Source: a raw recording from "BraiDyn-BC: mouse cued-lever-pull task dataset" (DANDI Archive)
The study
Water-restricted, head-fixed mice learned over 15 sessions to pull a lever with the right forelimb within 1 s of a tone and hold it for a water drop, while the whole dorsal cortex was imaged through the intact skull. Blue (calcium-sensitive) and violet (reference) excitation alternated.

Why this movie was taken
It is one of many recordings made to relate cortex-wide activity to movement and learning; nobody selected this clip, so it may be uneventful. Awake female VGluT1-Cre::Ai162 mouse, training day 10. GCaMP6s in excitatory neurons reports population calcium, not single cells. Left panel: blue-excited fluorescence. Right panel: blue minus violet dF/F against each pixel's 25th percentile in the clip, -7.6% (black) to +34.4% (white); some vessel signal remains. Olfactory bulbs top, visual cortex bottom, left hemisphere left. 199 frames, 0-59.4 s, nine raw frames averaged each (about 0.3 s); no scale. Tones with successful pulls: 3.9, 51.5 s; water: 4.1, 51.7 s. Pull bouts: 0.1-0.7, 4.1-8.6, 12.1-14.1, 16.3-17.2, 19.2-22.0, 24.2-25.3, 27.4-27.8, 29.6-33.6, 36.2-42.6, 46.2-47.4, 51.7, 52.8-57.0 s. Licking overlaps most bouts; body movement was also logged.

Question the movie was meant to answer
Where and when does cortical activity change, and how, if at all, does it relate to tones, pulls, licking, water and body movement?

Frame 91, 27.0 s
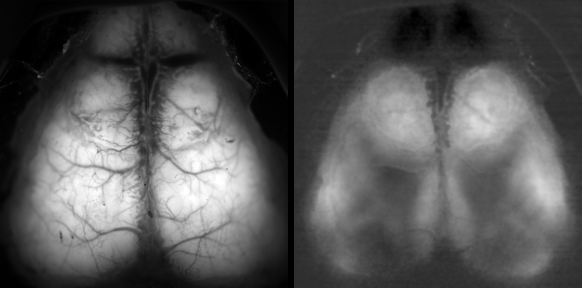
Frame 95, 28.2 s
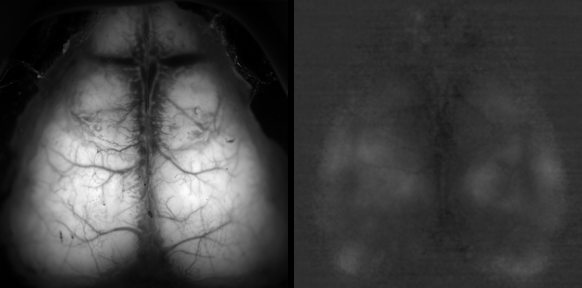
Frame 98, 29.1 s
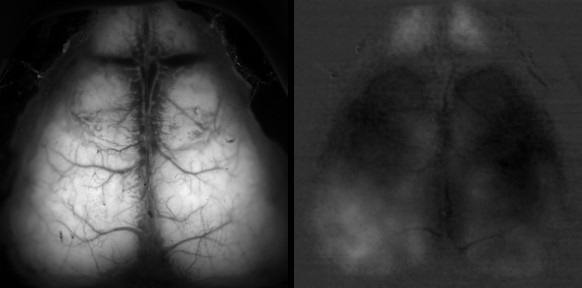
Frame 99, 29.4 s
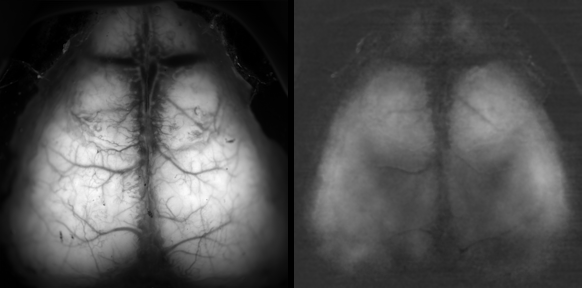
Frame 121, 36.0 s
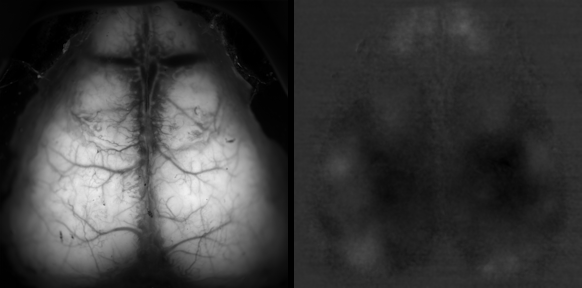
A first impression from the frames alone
Brief surges and sustained holding look like sign-inverted versions of one cortical map. Seen: at 27.0 s frontal lobes and lateral margins are bright while the mid-lateral territory is the relative low. At 32.1-33.9 and 39.0 s the same mid-lateral territory is bright while paired lateral frontal patches and, clearest at 33.9 s, far-lateral patches fall below baseline. A similar inverse appears at 1.5 and 21.9 s, after the 0.0 and 19.2 s surges. Notes describe these as separate hand-overs and frontal dips, not as one push-pull mode. Inference: an orofacial/preparatory network and a limb/body network may suppress each other, or the mouse may simply stop licking and whisking while it holds the lever. Lick contacts stop at 31.0 s, which favours the latter for 32-34 s. Bilateral frontal inhibition during holding would be the more interesting reading.

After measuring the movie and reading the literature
Movement onset and holding light different cortex
When a mouse starts a long lever pull the front of its cortex flashes and then fades more than a limb-like region does (14 of 16 long pulls in five recordings), but the two regions rise and fall together overall and do not act as a seesaw.

The push-pull reading did not survive its main test. Frontal and mid-lateral signals are positively correlated in this movie (+0.41; blue alone +0.53), in four other awake movies (+0.33 to +0.72) and under anaesthesia (+0.89), and the residuals stay positive after regressing pull, lick and load in 5 of 5 awake movies. The awake correlations exceed every circular shift. Tests I could not run: whisker and face regressors, all-session PCA, and any recording of inhibition.

What the first reader saw in selected frames is there. At 27.0 s lateral frontal cortex is at 19.4% and mid-lateral at 5.5%; at 33.9 s they are -2.2% and 8.3%. Maps at 0.0 and 27.0 s correlate at -0.59 to -0.73 with those at 1.5, 21.9, 33.9 and 39.0 s. Some cited frames fit poorly: 32.1 s has no frontal or far-lateral dip, and 1.5 s is not a hold. Over whole bouts the map is inverted in 4 of 5 here but 1 of 11 elsewhere.

The dips are bilateral and present in approximate blue, yet they lie inside quiet variation: 0 of 16 long bouts average more than 1 SD below quiet, and 4 of 16 are below its mean at all. Zero is each pixel's 25th percentile, so the display can make rest look like suppression. Choosing single frames also exaggerates the inversion. Averaging nine raw frames blurs onset order below 0.3 s but does not create the regional difference.

The account I keep is narrower than my first version. In 14 of 16 long bouts from five awake movies (four mice), frontal cortex keeps less of its onset peak than mid-lateral cortex; 13 of 16 in blue. The strict form, frontal back at rest while mid-lateral stays raised, holds in 8 of 16: 4 of 5 here, 3 of 4 and 1 of 2 in two other mice, and 0 of 3 and 0 of 2 in this mouse on day 9 and a further mouse. These counts are seen. That the surge is orofacial and the sustained part limb or trunk is inference (about 70%). Licking contributes but cannot be sole cause: 5 of 12 licking bouts pass the strict form.

The source paper already describes fast recovery of secondary motor cortex with persisting primary motor and somatosensory activity in an example session, and locomotion imaging reports broad onset activity that narrows to S1. Real orofacial deactivation is known in lick withholding. What is added is a negative result for push-pull. Limits: one-minute clips, unregistered ROIs, slow indicator, mid-lateral values partly clipped at the low end.

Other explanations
1. Absence of licking/facial movement sets frontal level (contributory, about 50%; compatible with the best explanation). For: main hold frames with licks 3.8, without 1.1; low-lick bouts pass the strict test in 3 of 4, licking bouts in 5 of 12; rec_16130864 frontal stays 4.3-7.9 with licking. Against: frontal is -1.4 at 30.9 s with licks until 31.0 s; rec_16131085 frontal 0.9-1.3 in two bouts with continuous licks. Three of the 4 low-lick bouts come from the main movie, so this is nearly one animal. Whisking untested.
2. Active bilateral frontal inhibition (about 6%). For: bilateral dips, present in approximate blue; 4 of 16 hold means below quiet (3 of 16 in blue). Against: 0 of 16 below by 1 SD, positive covariance. Needs cell-type or inactivation data; cannot be run.
3. Haemodynamic or baseline effect as the main cause (about 10%). Zero is each pixel's 25th percentile, so a quarter of frames fall below it by construction. Violet adds to the mid-lateral rise (32.1 s blue 16.1, difference 18.4), yet counts barely change in blue.
4. One true sign-inverting mode (about 5%). PC2/PC3 must be mixed-sign, being orthogonal to an all-positive PC1. In the anaesthetised clip PC2 resembles main PC2 (r 0.83) without a task, although mid-lateral is not opposite there. The all-session PCA asked for was not possible; 6 one-minute clips were used.

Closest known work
Nearest: PMC12307678 (opened). Same dataset; MOs transient, MOp/SS sustained after lever pull. Differs: trial average of one session, no inversion claim. Left as new: only the per-bout counts here and the negative test of push-pull; no new biology.
PMC10120783 (opened in passages): cortex-wide activation at locomotion onset that diminishes by steady-state walking, when S1 nodes are largest versus rest; drops below rest at motorized stopping, largest in peripheral nodes. Differs: walking, not lever holding.
PMC8285666 (opened in passages): genuine transient decrease in tongue/jaw cortex during lick withholding, with electrophysiology and causal tests. Differs: whisker-cued delay before licking.
PMC9671502 (opened in passages): negative phase about 5 s before self-initiated lever pulls. Differs: before the pull.
PMC11209646 (opened in passages): global voltage signal correlates positively with arousal. Papers on global signal removal in its reference list were not opened.

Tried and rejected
Global-signal-removed PCA gives contrast maps in all six movies including anaesthesia, but the removal promotes anticorrelation, so not counted as support. Lag search for delayed opposition, main movie: peak +0.43 with mid-lateral lagging 0.3 s; lowest value -0.05, where mid-lateral leads by 0.6 s; other5 reaches -0.18 at the same lead and other2 -0.01. Regression neither explains frontal fully nor reveals push-pull. My own first claim, that frontal returns to rest in holds generally, failed in half of bouts and was narrowed. Motion, duplicates and clipping: main movie motion small, no duplicates in any movie. A check failed on a syntax error; a check was truncated and rerun as a check.

